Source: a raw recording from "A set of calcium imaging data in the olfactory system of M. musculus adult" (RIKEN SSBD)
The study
In vivo two-photon GCaMP imaging of sensory neuron cell bodies, their axon terminals in glomeruli, and mitral/tufted cells, comparing activity during nasal airflow (natural breathing, artificial sniffing or continuous flow) and during odors at several dilutions.

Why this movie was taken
It is one of a series of guaiacol and acetophenone trials under periodic or continuous airflow, not chosen for what it shows. This trial is labelled guaiacol 1:1000 with continuous airflow in place of sniff pulses (both inferred from file labels; the odor itself may be pulsed). The target is olfactory bulb mitral/tufted cells, inferred to be dendrites in glomeruli; the GCaMP variant is not recorded. Both panels show the same 509 x 24 µm strip, 0.66 µm per pixel. Top, gray: fluorescence, fixed contrast, lightly smoothed. Bottom: dF/F against the mean of 47-52 s, 4 µm blur: black no change, red +30%, yellow +80%, white +150% or more, blue -25%, cyan -50%. 207 frames, 0.106 s apart, each the mean of 3 scans, cover 47.0-68.8 s of a 76 s recording. Odor time is not recorded; onset near 54 s is inferred from other sampled trials. No motion or bleaching correction, so tissue shift or focus drift can mimic signal changes.

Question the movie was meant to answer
Does fluorescence in this strip change around the inferred odor time under continuous airflow, and if so where, when and in which direction?

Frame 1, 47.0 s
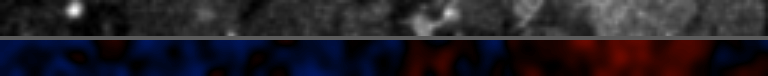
Mitral and tufted cells, the bulb's output neurons, are probably being sampled where their apical dendrites branch inside glomeruli. Each glomerulus pools axons from sensory neurons expressing one odorant receptor. Their glutamate depolarizes the tufts, calcium enters, and GCaMP brightens, while periglomerular and other interneurons inhibit both axons and tufts. In other work, airflow alone drives sensory axons in about half of glomeruli [PMC13116878], so nasal flow could excite this circuit by itself. Continuous flow removes the sniff pulses that normally package the input, and the trial asks which glomeruli guaiacol then excites or suppresses.

The odor is not expected for about 7 s, yet the tufts are not perfectly uniform. A broad patch of bright neuropil, roughly 70 µm across and so about the size of one glomerulus, sits about 8% above its own 47-52 s mean, while most of the dimmer tissue on the far side of the strip lies 3-4% below its mean. So small a regional split could be weak ongoing activity in one glomerulus, but a slight focus shift or scatter in the signal would look the same. The compact bright spot, about 10 µm wide, may be a tufted or periglomerular soma; its brightness alone does not indicate firing, since GCaMP expression varies between cells.

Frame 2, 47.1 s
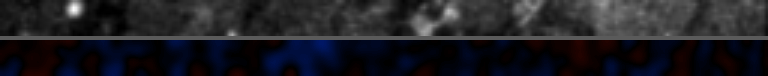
The tufts in the bright glomerulus-sized patch are now at their 47-52 s mean: the 8% excess has vanished within one frame, and the slight deficit across the dimmer tissue has mostly faded too, leaving weak, scattered patches of both signs.

A change this small and brief is weak evidence for activity. After a calcium rise, dendrites must extrude or buffer the calcium and GCaMP must then release it; in other neurons, even fast variants take roughly 0.14-0.28 s to lose half their signal [PMC10060165]. A near-complete loss in 0.1 s, with opposite deviations relaxing together, fits scatter or a slight tissue movement somewhat better, but an excess of a few percent is too small to time its decay reliably. The compact soma-like spot stays in place, so any movement was probably mainly in depth. No sustained response to continuous airflow is established yet.

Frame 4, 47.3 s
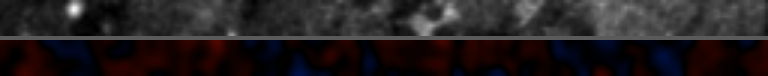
The tufts show no lasting activation here. The bright glomerulus-sized patch dips about 5% below its 47-52 s mean at 47.2 s, while the dimmer neuropil nearest the soma-like spot rises about 5% above its own mean. By 47.3 s the patch is back near its mean, leaving only faint, patchy deviations.

This weakly reverses the opening pattern, as a slight tilt through the focal plane could, bringing one region deeper into focus as the other leaves it. A half-cycle of about 0.2 s would suit breathing in an anesthetized mouse, but one reversal of a few percent cannot establish a rhythm and may be no more than scatter. Breathing-locked excitation and lateral inhibition are known in mitral/tufted cells, though GCaMP would blunt swings this fast. The soma-like spot and neuropil outlines hold their positions, so sideways drift is small. Pre-odor fluctuations of this size should not count as responses.

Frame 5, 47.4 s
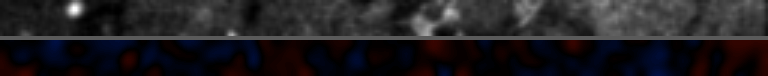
The tufts remain at baseline, with no glomerulus showing a coherent calcium change. The dimmer neuropil far from the bright glomerulus-sized patch slips from slightly above to slightly below its 47-52 s mean, and a small area beyond that patch rises weakly. These shifts are patchy, similar in size to the flicker between neighbouring frames, and do not follow a glomerular outline, so they are probably photon noise plus slight residual movement rather than excitation or inhibition.

The bright patch does not rebound above its mean but stays near or slightly below it. A regular rocking with the 0.2 s half-cycle I suggested would have predicted a rebound about now, so that rhythm loses support; the opening swing may have been one brief, irregular displacement. The soma-like spot holds its position and brightness. Continuous airflow therefore produces no detectable change over this interval, although a steady airflow-driven calcium level would be hidden within the baseline.

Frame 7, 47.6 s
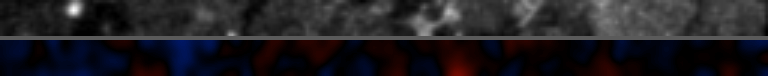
The mitral/tufted tufts stay near baseline, and no glomerulus gains or loses calcium as a unit. The clearest deviation is a weak dip, about 5% on average and 10% at its deepest, in a roughly 20 µm patch of dim neuropil about 70 µm from the soma-like spot. It appears at 47.5 s and is still there at 47.6 s, so it is a little more persistent than frame-to-frame flicker. Local inhibition that lowers resting calcium could do this, but in such dim tissue a few lost photons or a slight focus change would look the same.

A small rise sits at the edge of the bright structures around a dark, 10 µm gap, probably an unlabelled cell body or a capillary between glomeruli. A change confined to such a steep boundary suggests a small tissue shift more than firing. The bright glomerulus-sized patch dips faintly at 47.5 s and is back at its mean at 47.6 s, still with no regular rhythm.

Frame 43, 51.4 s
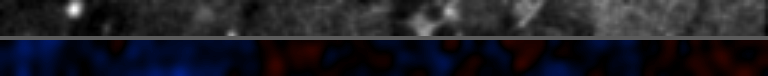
The mitral/tufted tufts remain at a fluctuating pre-odor baseline, with no lasting change since 47.6 s. The dip in dim neuropil about 70 µm from the soma-like spot was not sustained inhibition, because the same place is above its 47-52 s mean at 50.8 s.

A slower swing now covers that neuropil. An area slightly larger than one glomerulus is about 4% up from 50.8 to 50.9 s, crosses its mean near 51.1 s, and is about 4% below it by 51.4 s. The bright glomerulus-sized patch, which rose briefly by about 7-8% at 50.1 and 50.7 s, is slightly low and then slightly high over the same time. GCaMP could follow these changes, so weak spontaneous activity is possible, but they are no larger than the ordinary scatter of this baseline, and a slight tilt through focus would look alike.

The tufts carry no detectable 0.6 s rhythm. In trials of this series with periodic airflow, most of these same regions swing by about 5-10% at each artificial sniff before any odor. Its absence here shows that continuous flow has removed that sniff-locked drive, although a steady airflow-driven calcium level would be hidden within the baseline.

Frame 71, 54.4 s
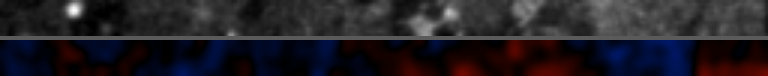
The mitral/tufted tufts in the bright glomerulus-sized patch are ending a brief, shared rise of fluorescence, possibly weak activity. The patch is about 11% above its mean at 53.8 s, 5% at 53.9 s, slightly below its mean from 54.0 s, and about 6% down at 54.4 s. The deficit stops at the boundary with the neighbouring neuropil, which is about 4% up.

The fall follows the glomerular outline, so ongoing activity remains as plausible as movement for swings of this kind. In other studies, external tufted cells burst spontaneously and with breathing, recruiting a whole glomerulus. The dip need not be inhibition, since a baseline averaged over such activity would sit above the quiet level. Tilt through focus or scatter remains possible, because the whole swing is small and fast; similar 6-8% rises occur at 52.3 and 53.1 s without a regular interval.

The rise was already present before 54 s, so it is unlikely to be guaiacol-evoked. Weak increases near the bright structures at 54.4 s are too new to count as odor responses.

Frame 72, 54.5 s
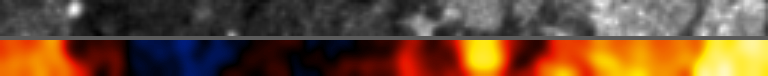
Mitral/tufted tufts in several glomeruli have now been excited almost together, probably the start of the guaiacol response. Within one frame, the bright glomerulus-sized patch goes from slightly below its mean to about 60% above it. Its neighbour across a dark boundary passes 100%, a compact area about 25 µm wide reaches about 80%, and the neuropil beside the soma-like spot, at the opposite end, gains about 50%. Calcium probably enters through voltage-gated channels and glutamate receptors as sensory axons fire together.

The long dim stretch between these regions stays near baseline or slightly below, so the input is selective; its weak deficit is not yet evidence of inhibition. The soma-like spot moves by no more than about half a micron, and raw fluorescence rises within existing glomerular outlines, so movement cannot explain gains this large. Some of the weak rises at 54.4 s may have been the foot of this response. A pressure step at valve opening could also drive mechanosensitive sensory neurons.

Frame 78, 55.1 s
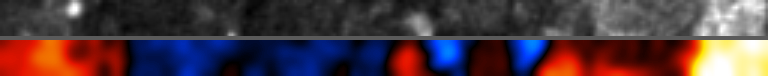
The excited glomeruli fire together briefly, then separate into three behaviours. At 54.6 s the bright glomerulus-sized patch and the compact area exceed 100%, its neighbour reaches about 150%, and the tissue beside the soma-like spot about 100%. Half of the dim stretch joins one frame late at about 30%, so I was wrong to call that whole stretch unresponsive. From 54.7 to 54.9 s the bright patch falls from about 120% to below 50%, and by 55.1 s it and the compact area are near baseline, so this indicator can follow rapid changes in the tufts. The neighbour dips to about 70% at 55.0 s, then returns above 130% at 55.1 s, as sensory drive or tufted-cell bursting probably resumes there.

Two small areas flanking the compact area fall from 54.7 s to about 25% below their mean, and a third below at their centres. The dim stretch also slips about 10% below its mean. Periglomerular and short-axon cells probably suppress ongoing firing there; the flanks' dip lags excitation and deepens smoothly, unlike the earlier flicker, though focus drift could add to it.

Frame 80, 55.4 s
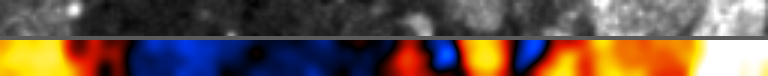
The responding glomeruli are firing a second, nearly shared burst, so the split I described at 55.1 s was partly the trough between two bursts. The neighbour of the bright patch leads by about 0.1 s, already high at 55.1 s and near 150% by 55.3 s. The compact area then climbs from about 6% to 70% on average, the bright patch reaches about 55%, and the neuropil beside the soma-like spot about 85%. Renewed sensory input re-excites the tufts, perhaps with external tufted cells amplifying it. Two bursts about 0.7 s apart cannot establish a rhythm, but in repeat guaiacol trials of this series the second burst falls within 0.1 s of the same time, which favours a repeated odor pulse over the animal's breath.

The dim half that joined the first burst does not join this one; it stays about 5% below its mean, and the half nearer the soma-like spot about 12% below. The two flanking areas remain about 20% down, easing slightly as tissue between them brightens, probably because some light spreads from it. That opposition over about 20 µm favours local inhibition over focus drift. The soma-like spot rises only weakly, so that cell is probably little driven.

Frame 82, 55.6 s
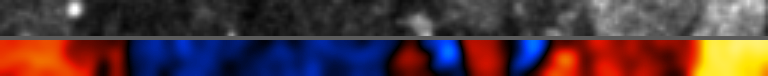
The second burst is ending, as drive to the tufts falls and calcium is cleared between 55.4 and 55.6 s. Every excited glomerulus declines together but to a different level: the compact area drops from about 70% to 22%, the bright patch from 55% to about 20%, and the neuropil beside the soma-like spot from about 85% to 40%. The bright patch's neighbour remains near 95%, probably because it receives the strongest input.

Suppression does not relax with the excitation. The two flanking areas deepen slightly, to about 20-25% below their mean and a third below at their centres, while the dim stretch becomes more evenly negative, at about 10% across some 170 µm. That span exceeds one glomerulus, so short-axon cells, whose processes reach many glomeruli [PMC7304284], could be lowering ongoing activity there. Fading scattered light from active neighbours could also unmask the dips near them. A slow focus drift remains possible in the dim stretch, although the soma-like spot stays put.

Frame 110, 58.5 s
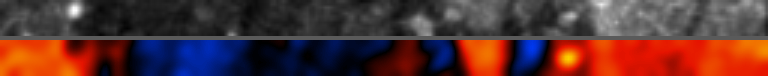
Guaiacol-associated drive is still repeatedly exciting the same glomeruli about 4 s after onset, one burst every 0.6 s since 54.6 s. Their tufts are near trough around 58.0-58.1 s, burst by 58.2-58.4 s and are falling by 58.5 s. The bright patch's neighbour leads, peaking at about 106%. Its peaks have fallen steadily from about 150% while those of the bright patch, near 60%, and the compact area, near 80%, have held, so the weakening belongs to that glomerulus, as receptor adaptation could produce. The tissue beside the soma-like spot reaches about 80%. Repeat guaiacol trials, with continuous or periodic airflow, burst within about 0.1 s of the same times, so the pace is set from outside the animal, probably by a pulsed odor, rather than by breathing or free-running tufted-cell networks.

The even suppression I described across the dim stretch has split. A glomerulus-sized half nearer the soma-like spot stays about 11-14% down throughout the burst, suggesting tonic inhibition. The other half has recovered and rises to about 8% in the others' trough, perhaps through phase-shifted input or rhythmic inhibition. The flanking areas have partly recovered, to about 10-15% below their mean.

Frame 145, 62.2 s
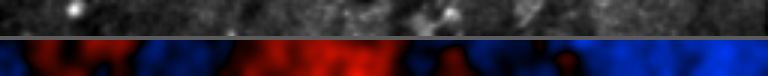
The glomeruli that burst during the response have fallen quiet. They kept bursting every 0.6 s until a last peak near 60.1 s and dropped below baseline by about 60.6 s, as expected if guaiacol pulses stopped. The bright patch now sits about 15% below its 47-52 s mean and its neighbour about 19%, with no burst for 1.6 s. Adapted sensory axons, lingering inhibition or loss of tonic activity included in the baseline could each explain that deficit. The compact area and the neuropil beside the soma-like spot are back near baseline.

Suppressed tufts have recovered, but only after the bursts: the flanks stay about 10% down until 61.6 s and reach baseline by 61.9 s, and the dim half nearer the soma-like spot rises from 12% down to around baseline. This favours odor-linked inhibition over permanent focus drift. The other dim half jumps up as the bursts end, to nearly 20% within about 0.3 s, peaks near 25% around 61.4 s and is now about 17-20% up, probably through rebound, disinhibition or delayed input. A repeat guaiacol trial shows the same deficits and the same rise in the same places, so a chance tilt of the tissue is unlikely.

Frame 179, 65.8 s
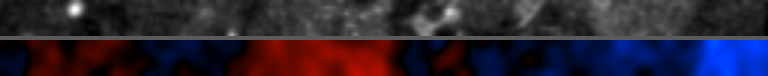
The glomeruli are returning from the guaiacol response at different rates, so the shared deficit I described at 62.2 s has split. The bright patch has recovered from about 15% below its 47-52 s mean to roughly 5-9% below, reaching 2% below at 65.3 s. Its neighbour, the strongest responder, has instead deepened from about 19% to 23% down, across a sharp glomerular border. That difference favours glomerulus-specific after-effects, such as receptor adaptation or presynaptic inhibition scaled to prior drive. In other work, weakened glomerular responses after a long odor arose in the sensory neurons, since nerve stimulation still worked normally [PMC4585128]. The patch also recovers without bursting again, so missing pre-odor bursts explain its earlier deficit less well.

The flanking areas stay near baseline, as does the dim half nearer the soma-like spot, which fluctuates weakly; this supports reversible, odor-linked suppression. The other dim half is still raised about 15% more than 3 s on. Brief rebound from inhibition would probably have faded, so prolonged disinhibition or slow input is likelier. No large bursts recur through this cycle, although airflow is presumably continuing.

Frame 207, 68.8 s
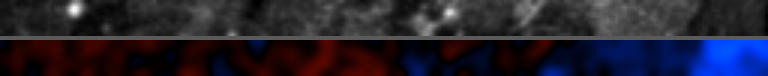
The circuit is settling, with one exception. The dim half that stayed raised after guaiacol is losing its excess: from about 15% above its 47-52 s mean at 65.8 s, it now fluctuates around 5% and briefly reaches baseline at 68.6 s. This slow return suggests fading disinhibition or late input and argues against permanent focus drift. The bright patch stays within about 7% of its mean, with no burst through this cycle.

The strongest responder, the patch's neighbour, has levelled off about 23% down, with the same sharp glomerular border. Lasting receptor adaptation or presynaptic inhibition may be holding its sensory input down, and loss of tonic activity included in its baseline could contribute. Local focus drift is less likely, because a repeat guaiacol trial leaves the same glomerulus with a nearly identical deficit. Continuous airflow, if still on, is not driving bursts here, so the earlier bursts were probably odor-dependent.

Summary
Mitral/tufted dendrites in glomeruli integrate excitation from receptor-specific sensory axons with inhibition from local interneurons, and GCaMP reports the resulting calcium. From 47.0 to 54.4 s, regional swings were mostly below about 10%, without the 0.6 s rhythm that artificial sniffs impose before odor in periodic-airflow trials. At 54.5 s several glomeruli were excited almost together. By 54.6-54.7 s the neighbour of the bright patch reached about 150%, the top of the display scale, and the bright patch, the compact area and the neuropil beside the soma-like spot about 100-130%. These sizes are probably lower limits, because the detector offset was not removed.

Ten bursts followed at 0.6 s intervals, the last near 60.1 s. In the neighbour their peaks fell from about 150% to 83% and their troughs from about 70% to 12%; peaks elsewhere held after the first burst. Small flanking areas fell 20-30% and the dim half nearer the soma-like spot 10-15%, then both recovered within about 1.5 s of the last burst. The other dim half dipped, rippled weakly out of step with the bursts, then rose to about 25% as they ended and declined slowly. The neighbour fell below baseline at about 60.5 s, deepened until about 64 s and stayed about 23% down at 68.8 s.

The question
Yes, fluorescence changes in both directions. Abrupt excitation begins at 54.5 s in the bright patch, its neighbour, the compact area and the tissue at the opposite end, and ends by about 60.5 s. Decreases begin within 0.5 s of onset in the flanks and dim stretch; later decreases follow in the bright patch, which nearly recovers, and in its neighbour, which does not.

The answer is clear for excitation, whose size and glomerular borders rule out simple movement. It is also fairly firm for suppression: a repeat guaiacol trial reproduces the pattern closely, during and after the odor, while acetophenone with the same airflow excites the flanks and the later-rising dim half instead. The pattern is therefore odor-specific in part, but valve timing was not recorded and no blank trial was compared, so a pressure contribution to the first burst cannot be excluded.

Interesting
1. Rhythm under continuous airflow. Several glomeruli burst at about 1.7 Hz only during the response. Two other guaiacol trials, one with periodic airflow, burst within about 0.1 s of the same times, and the interval matches the artificial sniff period. I am confident that an external clock, most likely a pulsed odor, paces it rather than breathing or free-running tufted-cell networks. Recording odor concentration at the nose, or delivering steady odor in steady flow, would settle it.

2. Suppression beside excitation. The flanks fell within tens of micrometres of the excited compact area and recovered after the bursts. They light up for acetophenone, so they are functional tissue with different odor tuning, suppressed here probably by interglomerular inhibition. My confidence is moderate. Block GABA receptors or silence short-axon cells.

3. A lasting deficit in the strongest responder. It deepened before levelling off and recurs in a repeat trial, so focus drift is unlikely. Sensory-neuron adaptation is a good candidate, since other work traced weakened glomerular responses after a long odor to the periphery [PMC4585128]; presynaptic inhibition or an after-hyperpolarization could also explain it. Confidence in the mechanism is low. Image sensory axons and tufts together, vary concentration, and probe recovery with paired odor pulses.

